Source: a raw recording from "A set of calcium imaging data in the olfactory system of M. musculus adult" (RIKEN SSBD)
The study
In vivo two-photon GCaMP imaging at several levels of the adult mouse olfactory system (sensory neurons, their axon terminals, mitral/tufted cells), comparing activity during nasal airflow and during odors.

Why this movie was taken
It is one of several "on running wheel" strip recordings, scanned fast enough to follow single sniff cycles. The signal is GCaMP6f (Thy1 line) in olfactory bulb mitral/tufted cells; that these are dendrites in glomeruli is inferred. Awake natural breathing is inferred from the file name, although the archive title says artificial sniffing. No odor is listed and there is no breathing or running trace, so sniff times are unknown. Both panels show the same 437 x 24 µm strip (0.66 µm per displayed pixel, enlarged 3x). Top: fluorescence in gray, fixed contrast, lightly smoothed. Bottom: dF/F against the whole-movie mean, 5 µm blur: black no change, red +30%, yellow +80%, white +150% or more, blue -25%, cyan -50%. Because the baseline is a mean, blue means below average, not necessarily inhibition. 424 frames, 0.035 s apart, cover 60.0 to 74.9 s of a 480 s recording. Motion and bleaching are uncorrected; tissue movement can mimic signal changes. The excerpt was not chosen for any event.

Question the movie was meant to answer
Does mitral/tufted calcium vary over time without a listed odor, where along the strip, and is any variation rhythmic?

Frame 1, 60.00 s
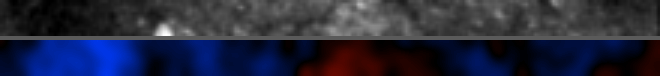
Mitral and tufted cells are the output neurons of the olfactory bulb. In mice each typically sends one apical dendrite into a single glomerulus, where axons of sensory neurons sharing one odorant receptor release glutamate onto it. Synaptic input and dendritic spikes let calcium in, and GCaMP6f reports that rise, slightly smoothed by its own kinetics. In other work, breathing alone drives this pathway: sensory neurons can respond to airflow pressure as well as to odorants, and periglomerular and other inhibitory neurons shape the output. This strip is long enough to cross several glomeruli, so the recording asks whether, with no odor listed, their calcium fluctuates together or separately, and whether it does so at a breathing rhythm.

At this moment activity is uneven. Dendrites in a brighter, probably glomerular patch near the middle sit slightly above their own mean, over a span close to one glomerulus wide. A dim stretch near one end is roughly 15 to 22% below its mean, suggesting that its cells are between bouts of activity, though tissue movement could also lower it. A compact bright profile beside that stretch, perhaps a dendrite or cell body, is near average despite strong fluorescence. One frame cannot reveal rhythm or sniff phase.

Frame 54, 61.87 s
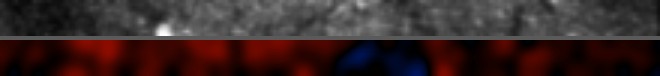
Mitral and tufted dendrites keep fluctuating without settling, and neighbouring parts of the strip act as separate units. The first clear burst belongs to a second patch, beside the middle one on the side away from the compact bright profile. Its dendrites climb from near their mean at 60.28 s to about 15% above by 60.35 s, hold until 60.46 s, and are back near their mean by about 0.1 s later. The rise fills roughly 65 µm, a plausible glomerular width, and stops at a dark gap beyond which the outer stretch is falling. At 61.13 to 61.30 s the roles reverse: the middle patch, the outer stretch and the dim end all rise by up to about 15 to 20%, while the second patch dips below its mean. By 61.55 s the middle patch alone stays high as both flanks fall.

Probably these patches are glomeruli, each with its own receptor input and local inhibition, and some of them also share a drive. GCaMP6f is fast enough for such swings: in a Thy1 line its half-decay was about 140 ms in cortex (PMC4177405).

The compact bright profile and other landmarks stay within about 1 µm, arguing against large sideways movement but not against focus shifts. The dim end also peaks, near 61.69 s, but it is weaker evidence because low baseline fluorescence exaggerates percentage noise.

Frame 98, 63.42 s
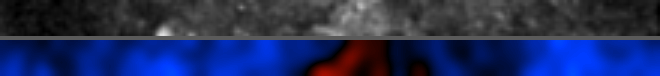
Two probable glomerular territories become active in turn. First, dendrites in the long stretch between the compact bright profile and the middle patch rise together with that patch, reaching about 20% above their mean by 62.54 s, with the outer stretch also raised. The second patch stays below its mean through this, so it does not share the drive. Then it fires its own burst: about 10% below its mean at 62.40 s, it reaches about 23% above by 62.89 s, 30% at its brightest, and is near average again by 63.17 s. The rise again spans about 65 µm, and the middle patch is slightly low at its peak, so one strip-wide brightness change cannot explain it. A short burst of receptor input exciting mitral and tufted dendrites that share this glomerulus is the likely cause.

By 63.42 s, the outer stretch is about 20% below its mean and the stretch beside the compact profile about 16% below, while the middle patch stays slightly above. Dendrites there may be between bursts. The compact profile has also dimmed by about 20% without shifting more than 1 µm, so it could be losing calcium too, or tissue depth could have changed. These isolated events do not by themselves establish a breathing rhythm.

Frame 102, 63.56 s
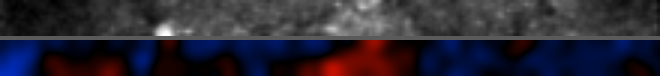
Nearly the whole strip dips and rebounds together over about 0.1 s, unlike the local transient at 62.89 s. At 63.45 to 63.49 s the outer stretch and the stretch beside the compact profile are about 20 to 25% below their means, the second patch about 10 to 15% below, and the middle patch back near its mean. By 63.56 s the middle patch is about 11% above average, roughly 20% at its brightest. The compact profile has gone from about 25% below average to slightly above it, and most of the flanks are close to their means.

A breath could do this: airflow-driven receptor input reaching several glomeruli at once would raise calcium in many mitral and tufted dendrites, and GCaMP6f can rise this fast. A brief change in tissue depth is the main alternative, because unrelated structures change in step and the middle patch loses its signal within a few frames. Sideways movement stays below 1 µm, so it is a poor explanation. My "between bursts" reading of the low flanks at 63.42 s remains uncertain. The middle patch stays higher relative to its mean than the flanks throughout, consistent with its own drive. One cycle cannot show rhythm.

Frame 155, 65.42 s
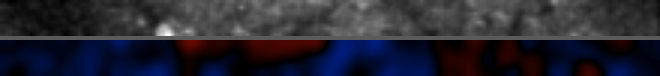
Mitral and tufted dendrites in the outer stretch, beyond the dark gap, now brighten in a train of fast pulses. Peaks come near 63.73, 63.91, 64.09, 64.23 and 64.40 s, roughly 0.17 s apart, and the largest reaches about 25% above the mean. Successive sniffs could produce such a train: awake rodents sniff at about 2 to 12 Hz, and output neurons follow sniffs even without odor (PMC7378796). Mice running head-fixed also step at about 3 to 8 Hz (PMC7046600), so stride-linked tissue movement is another source at this speed. The signal stops at the dark gap, so the outer stretch is probably a third glomerulus with its own receptor input, and the sharp border argues against movement of the whole field.

Territories differ in how they join in. At 64.44 s most of the strip is raised, including the second patch. The outer stretch and the long stretch beside the compact profile then climb together from 65.11 s, reaching about 25% and 18% above their means by 65.25 to 65.28 s, while the second patch stays below its mean and the middle patch close to it. Both fall back by 65.42 s. Shared airflow drive to some receptor types but not others could group them this way. The middle patch's drive now looks intermittent, not ongoing as I suggested.

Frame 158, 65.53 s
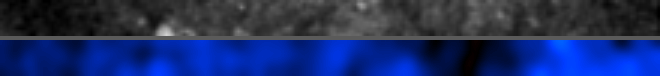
Mitral and tufted dendrites in almost every territory lose signal together over about 0.1 s, a second shared dip after the one at 63.45 to 63.49 s. From near their means at 65.42 s, the middle patch and the stretch beside the compact profile fall to about 16% below by 65.53 s and the outer stretch to about 21% below, stepping down frame by frame.

The second patch is the exception: its dendrites stay within about 5% of their mean throughout, although they lie between territories that both fall. That exemption stops at the dark gap on one side and at the middle patch on the other. Its receptor input may simply be different from its neighbours', or local activity may offset a shared decline. Last time the middle patch was the one held up, so the exception is not fixed to one glomerulus.

A lull in airflow-driven input would lower calcium in several glomeruli, and if their dendrites are normally active a fall this fast is possible for GCaMP6f. The compact profile dims in step without moving sideways. A uniform depth shift does not readily spare one patch in the middle of the strip, but an uneven one could contribute. Two dips 2 s apart do not establish a breathing rhythm.

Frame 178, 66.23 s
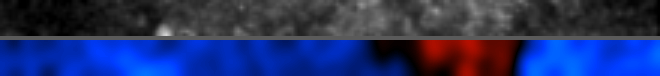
Mitral and tufted dendrites in the second patch become active on their own, the strongest local contrast so far. They sit near their mean at 65.64 s, reach about 19% above by 65.78 s, ease, then peak at about 37% above at 66.13 s, over 45% at the brightest, before losing more than half of that by 66.23 s. The rise fills the same roughly 65 µm territory as at 62.89 s. Across the dark gap it turns into a deficit of about 20% in the outer stretch within some 15 µm, supporting one recurrently active glomerulus whose dendrites share receptor input.

Its neighbours mostly stay below their means. At 65.99 s the stretch beside the compact profile recovers to its mean and the outer stretch partly recovers, without a matching jump in the patch. That independence makes movement a poor explanation for the burst. Inhibition from this glomerulus could hold neighbours down, but they were already low beforehand. Because that low state largely persists for about 0.7 s, the 65.53 s dip was not just a momentary focus twitch.

The two peaks, about 0.35 s apart, could follow separate sniffs, but one interval is not a rhythm.

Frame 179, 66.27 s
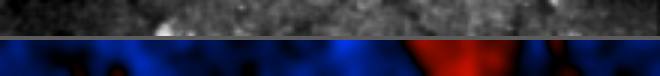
Mitral and tufted dendrites in several territories regain signal almost together, within one 0.035 s frame. The outer stretch gains most, going from about 26% below its mean to about 4% below, with a small spot above. The stretch beside the compact profile and the dim end recover by about 10 to 15%. The middle patch does not: it stays about 12% below its mean. The second patch holds at roughly 16% above, so its dendrites do not share the jump either; perhaps decay of its burst offsets a shared rise.

A new sniff could start calcium entry in some glomeruli at once, and GCaMP6f can begin to rise this fast. The compact profile brightens in the same frame, and a bright structure reappears at the edge of the strip inside the outer stretch. That structure brightens with the rest of its territory, so it need not mean a new focal plane. A uniform depth shift would not easily lift the outer stretch while leaving the middle and second patches unchanged, but an uneven tissue shift remains possible. One frame cannot show whether the recovery lasts.

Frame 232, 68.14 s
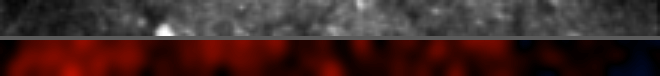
Mitral and tufted dendrites in the second patch fire a further burst in this interval, and the strip ends in a shared modest rise. The previous burst is over by 66.34 s. The patch recovers to about 8% above its mean at 66.90 s and peaks near 18% at 67.08 s, while the dim end is low and most other territories are near their means. It then sinks to about 11% below by 67.82 s. From 68.03 to 68.10 s nearly every territory, including the outer stretch, is raised by about 5 to 15%. One sniff exciting several glomeruli could do this. The outer stretch drops back to its mean by 68.14 s while the others stay up, so its dendrites lose the shared rise first.

The dim end tells a different story: it is raised around 66.55 s, low from 66.76 s until about 67.6 s, and raised again at 68.14 s. A small round profile beside it and a thin oblique process beside the middle patch brighten together around 67.4 to 67.9 s, though they lie in different territories. That suggests slow drift of the focal plane, so the dim end is poor evidence for sniff-driven calcium.

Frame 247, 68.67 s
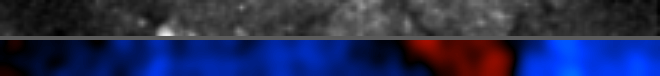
Mitral and tufted dendrites on either side of the dark gap first rise together, then part. At 68.24 to 68.28 s the outer stretch and the second patch both reach about 10 to 17% above their means. The outer stretch, near its mean at 68.14 s, had last risen at 68.07 s, so this looks like the next pulse of the same dendrites, about 0.17 s later. It then falls stepwise, to about 22% below its mean by 68.67 s. The second patch returns near its mean at 68.45 to 68.49 s, bursts to about 24% above at 68.59 s and loses about half of that by 68.67 s. Its sharp edge at the gap again suggests a separate glomerulus with its own receptor input. The outer decline began first, so inhibition from this burst could deepen it but probably did not start it. Meanwhile the middle patch dips at 68.31 to 68.38 s and recovers to about its mean by 68.49 s.

By 68.67 s most other territories are low too, as around the second patch's earlier burst at 66.13 s. This could be a recurring state of weak shared drive. The compact profile also dims, so a depth change could contribute, although it would have to spare the second patch. One pulse interval does not settle the rhythm.

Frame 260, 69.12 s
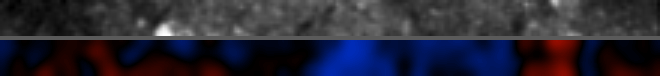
Mitral and tufted dendrites pass through a third strip-wide low, then recover territory by territory. The second patch's burst is gone by 68.74 s. Signal bottoms near 68.81 to 68.84 s, with the outer stretch about 33% below its mean, the stretch beside the compact profile about 26% and the middle patch about 22%. The second patch is less affected and reaches its own low, about 15%, slightly later. A span of about 55 µm at the dim end recovers first, slightly above its mean by 68.98 s, while the outer stretch stays low through 69.05 s. Staggered sniff-driven input to different glomeruli could produce this order.

The outer stretch then gains about 30% within 0.07 s, ending slightly above its mean at 69.12 s, as the stretch beside the compact profile returns to its mean. GCaMP6f can rise this fast. The compact profile brightens and the edge structure reappears, as at 66.27 s, so tissue returning to one depth could add to it. But the middle and second patches remain low, so any shift would have to be uneven, and sideways movement is below 1 µm. A shared onset of airflow-driven input to some receptor types fits at least as well.

The three shared lows, about 2 and 3.3 s apart, are too irregular and slow for typical awake mouse sniffing.

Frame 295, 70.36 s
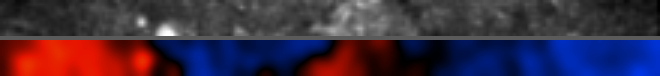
Mitral and tufted dendrites go from a brief shared rise back to separate activity. The outer stretch leads, about 9% above its mean by 69.16 s. The middle patch follows, from about 12% below at 69.12 s to about 10% above by 69.30 to 69.37 s. Around 69.44 to 69.55 s most territories are raised, while the second patch stays near its mean. Sniff-driven input reaching glomeruli at different delays could do this. The outer stretch sinks below its mean by 69.86 s. The second patch rises to about 17% above at 70.14 s, again stopping at the dark gap, and is low by 70.36 s, supporting its recurrent, independent drive.

The dim end then shows its largest rise, about 39% above its mean at 70.29 s and still near 29% at 70.36 s, as the outer stretch falls to about 15% below. Dendrites there may have fired. But a small round profile beside it and the oblique process near the middle patch brighten together from about 70.0 s and stay bright, and they lie in different territories. A slow drift in focal plane therefore probably contributes, and this end's low baseline exaggerates the change. Rhythm cannot be judged from these slower events.

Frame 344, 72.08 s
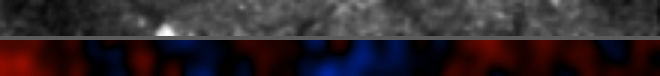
Mitral and tufted dendrites in the outer stretch produce their strongest rise so far, and the second patch joins only part of it. At 71.20 s the second patch is about 11% below its mean, bounded by the gap and the middle patch, while the dim end is raised by about 20%. By 71.52 s the outer stretch is about 17% above and the second patch about 9%. The outer stretch then peaks near 28% at 71.59 to 71.62 s as the second patch falls back close to its mean. At 71.80 to 71.84 s the second patch rises again while the outer stretch eases, and both are near their means by 72.08 s. The stretch beside the compact profile barely joins, although it often rises with the outer stretch. Probably these are separate glomeruli whose inputs sometimes overlap, so the gap need not separate opposing activity.

The small round profile, bright since about 70.1 s, nearly fades at 71.52 s and returns by 71.80 s together with the oblique process. Such joint reappearance suggests a shared focal plane, so the round profile is poor evidence for raised calcium. The dim end's swings may also be partly movement. The outer rise has no such match in those structures at its start.

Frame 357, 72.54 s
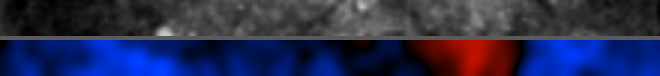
Mitral and tufted dendrites in the second patch fire another burst while their neighbours fall below average around them. They sit slightly above their mean until 72.33 s, then climb to about 27% above by 72.47 s, nearly 40% at the brightest, and lose nearly half of that by 72.54 s. The 72.40 s step is partly shared, since the middle patch and nearby flank also rise, but only the second patch keeps climbing as they fall, so its own receptor input probably adds to a common drive.

The outer stretch drops below its mean by 72.15 s, before the burst, recovers briefly at 72.40 s, and then reaches about 16% below. It was also low or falling around the bursts at 68.59 and 70.14 s, but not at 62.89 or 67.08 s, so the order is not consistent. Independent inputs, a sniff-phase difference or slow alternation could all produce it; inhibition from the burst could only deepen the fall. The compact profile jumps by about 1 µm and then dims from 72.43 to 72.54 s, so tissue movement probably contributes to the final widespread low, though it cannot explain the patch's burst. The noted bursts remain seconds apart and irregular, unlike typical awake sniffing.

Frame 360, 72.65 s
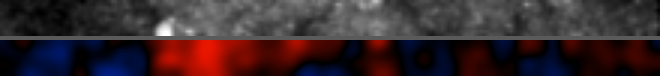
Mitral and tufted dendrites beside the compact profile, toward the middle patch, become the most active part of the strip as the second patch's burst ends. Their stretch climbs from about 8% below its mean at 72.54 s, through near average at 72.58 s, to about 16% above at 72.65 s, with the strongest part near 28%. That part spans about 75 µm, with a weaker extension toward the middle patch. It lies within the stretch that rose as a unit at 62.54 and 65.28 s, so this may be another glomerulus receiving its own receptor input. A rise over three frames is plausible for GCaMP6f.

The second patch falls from about 15% above to near its mean, while the outer stretch recovers from about 16% below. A new sniff could drive glomeruli unevenly as the earlier burst decays. However, tissue near the compact profile shifts by about 1 µm around this time, the profile brightens, small bright spots sharpen beside it, and the dim end stays low with an abrupt border there. Local movement may therefore supply part of the rise, though a uniform depth shift cannot explain the second patch's fall.

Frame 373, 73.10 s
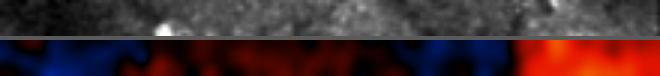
Mitral and tufted dendrites beyond the dark gap, in the outer stretch, enter a strong burst of their own. From about 8% below their mean at 72.89 s they reach 15% above at 72.96 s, ease, then reach about 30% at 73.10 s, with spots near 40%. The rise fills about 95 µm, to the strip's end, and stops sharply at the gap while the second patch stays slightly low. A glomerulus receiving its own receptor input fits. The compact profile stays steady, arguing against a uniform depth shift. The bright edge structure brightens in proportion to its territory, so it adds no separate sign of movement.

The burst builds in pulses: outer peaks at 72.65, 72.80, 72.98 and 73.10 s come about 0.15 to 0.18 s apart, close to the spacing of the pulses at 63.73 to 64.40 s. Near 6 Hz, this is a plausible sniffing rate for an awake mouse (2 to 12 Hz in PMC7378796). Stepping at 3 to 8 Hz (PMC7046600) overlaps it, so stride-linked movement or activity is not excluded.

The stretch beside the compact profile loses most of its rise by 72.72 to 72.79 s, during the tissue shift near 72.7 s, so movement probably helped shape that event.

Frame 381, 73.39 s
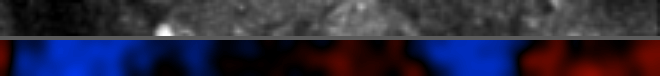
The outer dendrites' burst ends in steps, with no larger one replacing it. Mitral and tufted dendrites there peak at about 33% above their mean at 73.14 s, drop to 19%, rebound to about 25% at 73.24 to 73.28 s, then fall to about 7% by 73.39 s. A loss over about 0.25 s fits calcium clearance and GCaMP6f decay, while the rebound suggests input keeps arriving in pulses as the burst fades. It comes roughly 0.12 s after the last peak, close to the spacing seen on the way up, so it supports a fast rhythm rather than breaking it. The bright edge structure stays in place throughout, so movement seems a small part of this burst.

The stretch beside the compact profile briefly joins, about 14% above its mean at 73.17 s, and is back near its mean by 73.39 s. Shared airflow drive could reach both glomeruli, as at 65.28 s. The second patch sinks to about 16% below its mean as the outer stretch falls, so an outer decline does not always bring its burst. The middle patch stays near or slightly above its mean, and the compact profile is steady.

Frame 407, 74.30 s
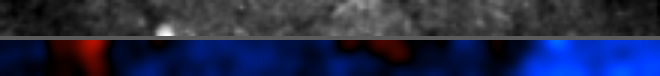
Mitral and tufted dendrites in the outer stretch keep pulsing as their signal drains. Peaks near 73.42, 73.60, 73.74 and 73.95 s, about 0.15 to 0.2 s apart, continue the spacing of the preceding burst while their height falls from about 14% to 7% above the mean. This is what repeated sniffs with weakening drive would look like. The outer dendrites then fall to about 22% below by 74.30 s, slowly enough for calcium clearance and GCaMP6f decay after input wanes. Other territories follow a slower course. By 73.53 s the stretch from the compact profile to the middle patch is raised by about 5 to 11% while the second patch is slightly low. The second patch then rises to about 10% above its mean by 73.81 s and again at 73.95 s, and most territories are slightly raised at 73.98 s.

Movement still competes for the slow changes. The small round profile and the oblique process brighten together from about 73.56 to 74.0 s, suggesting slow focal drift, and the dim end's late rise is weak evidence on its low baseline. Those structures do not pulse with the outer dendrites, so this drift is a poor explanation for the fast peaks. Stride-linked effects remain possible.

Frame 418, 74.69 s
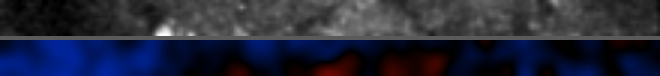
Mitral and tufted dendrites pass through another strip-wide low, then recover unevenly. The outer stretch sinks to about 31% below its mean by 74.44 s, when the stretch beside the compact profile is about 18% below, the second patch 13% and the middle patch 7%. By 74.51 s the outer dendrites have regained about three quarters of that loss, and the middle patch is near its mean. The second patch follows, about 7% above its mean at 74.55 s and stopping at the dark gap. A new sniff driving these probable glomeruli at slightly different delays could produce this order.

The compact profile dims and recovers in step, and the bright edge structure reappears with the rest of the outer stretch. A depth change could therefore contribute, but sideways movement stays below 1 µm and the territories fall by very different amounts, as different glomerular drives would predict. The dim end drops and stays low. The second patch loses its small rise by 74.62 s, so this is weaker evidence of a burst than at 72.47 s. These shared lows are irregular and seconds apart, so they do not carry the faster, roughly 6 Hz pulsing seen in the outer stretch.

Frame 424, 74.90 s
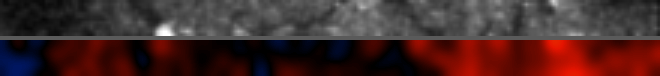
Mitral and tufted dendrites finish the excerpt with a rise that starts in one territory and then reaches others. Dendrites from the compact profile toward the middle patch lead, about 5 to 8% above their mean by 74.72 to 74.76 s. The outer stretch is still about 8% low at 74.79 s, then climbs over three frames to about 18% above by 74.90 s. The second patch rises to about 15% with it across the dark gap, while the middle patch stays near its mean. Probably a sniff drives these two glomeruli together, a speed GCaMP6f can follow. The compact profile brightens only slightly, so a uniform depth shift is a poor explanation.

Over these 15 s, calcium probably varies glomerulus by glomerulus without a listed odor, on top of shared swings that may include some movement. The excerpt also carries a fast rhythm. Outer dendrites pulse near 5.7 Hz, with weaker, coherent pulses in the stretch beside the compact profile and in the middle patch, but no clear peak in the second patch that lies between them. That territorial pattern fits sniff-linked input to some glomeruli better than movement of the whole tissue. Without a breathing or running trace, sniffing cannot be separated from stepping.

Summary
Mitral and tufted cells carry the olfactory bulb's output. Each typically receives receptor input through one apical dendrite in one glomerulus, and local inhibition shapes its response. GCaMP6f reports the resulting calcium, slightly smoothed. In other work, output neurons follow the sniff cycle even without odor (PMC7378796).

Here the dendrites never settled, and the strip divided into sharply bordered territories, probably glomeruli. A second patch, about 65 µm wide, rose largely on its own at 60.42, 62.89, 66.13, 67.08, 68.59, 70.14 and 72.47 s, reaching about 15 to 37% above its mean. Beyond a dark gap, the outer stretch rose near 64.09, 65.28, 71.62 and 73.14 s, by about 25 to 33%. It varied together with the long stretch beside the compact profile (correlation 0.72) and, less strongly, with the middle patch (0.51), but not with the second patch (-0.11). On the slower swings rode a fast one: outer dendrites pulsed about every 0.17 s.

Shared lows near 63.47, 65.6, 68.81 and 74.44 s overlaid this activity. The second patch stayed near its mean at 65.6 s. The compact profile dimmed with these lows, so depth changes may have contributed.

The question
Largely answered for this excerpt. Fluorescence varies without a listed odor, and much of the variation is probably calcium: the second patch burst while its neighbours were near or below average, and changes often stopped or reversed at the same borders. Sideways movement rarely exceeded 1 µm, mainly near 72.4 to 72.8 s. Variation reaches the whole strip, but the dim end is unreliable because it partly follows slow focal drift.

Some of the variation is rhythmic. The outer stretch has a spectral peak near 5.7 Hz, about five times the surrounding spectrum and beyond what random noise with the same slow fluctuations produces. The stretch beside the compact profile shares it, and the middle patch does so more weakly. The second patch has no clear peak, although an added 2% oscillation there would have been detected. Structures that report slow focal drift show no 5.7 Hz peak. Another recording from the same series has a similar peak near 5.4 Hz; two more have weaker ones that do not stand clear of noise. The frequency fits awake sniffing (2 to 12 Hz, PMC7378796) but also stepping (3 to 8 Hz, PMC7046600), so a breathing origin is likely rather than shown. Breathing, running and depth were not recorded.

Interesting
1. The 5.7 Hz pulsing is strong in the outer stretch and the stretch beside the compact profile, yet not evident in the second patch between them. Receptor types may differ in airflow sensitivity. Confidence is fairly high that the rhythm differs by territory, and moderate that sniffing drives it. Record breathing and paw movements together, and compare with naris occlusion.

2. The second patch's bursts recur about 0.3 to 2.5 s apart, nearly independently of every other territory. The outer stretch was often low around them, but no more than chance predicts in 12 bursts, so inhibition between these glomeruli is not shown. Slow changes in sniffing, running state or local excitability could gate the bursts. Analyze the full 480 s, then silence periglomerular or short-axon cells.

3. At 5.7 Hz the stretch beside the compact profile and the middle patch trail the outer stretch by about 20 to 30 ms. Different sniff phases between glomeruli, or between mitral and tufted cells, could cause this. The lag is shorter than one frame, so confidence is low to moderate. Image faster, align to inhalation and add a calcium-insensitive marker to remove depth changes.

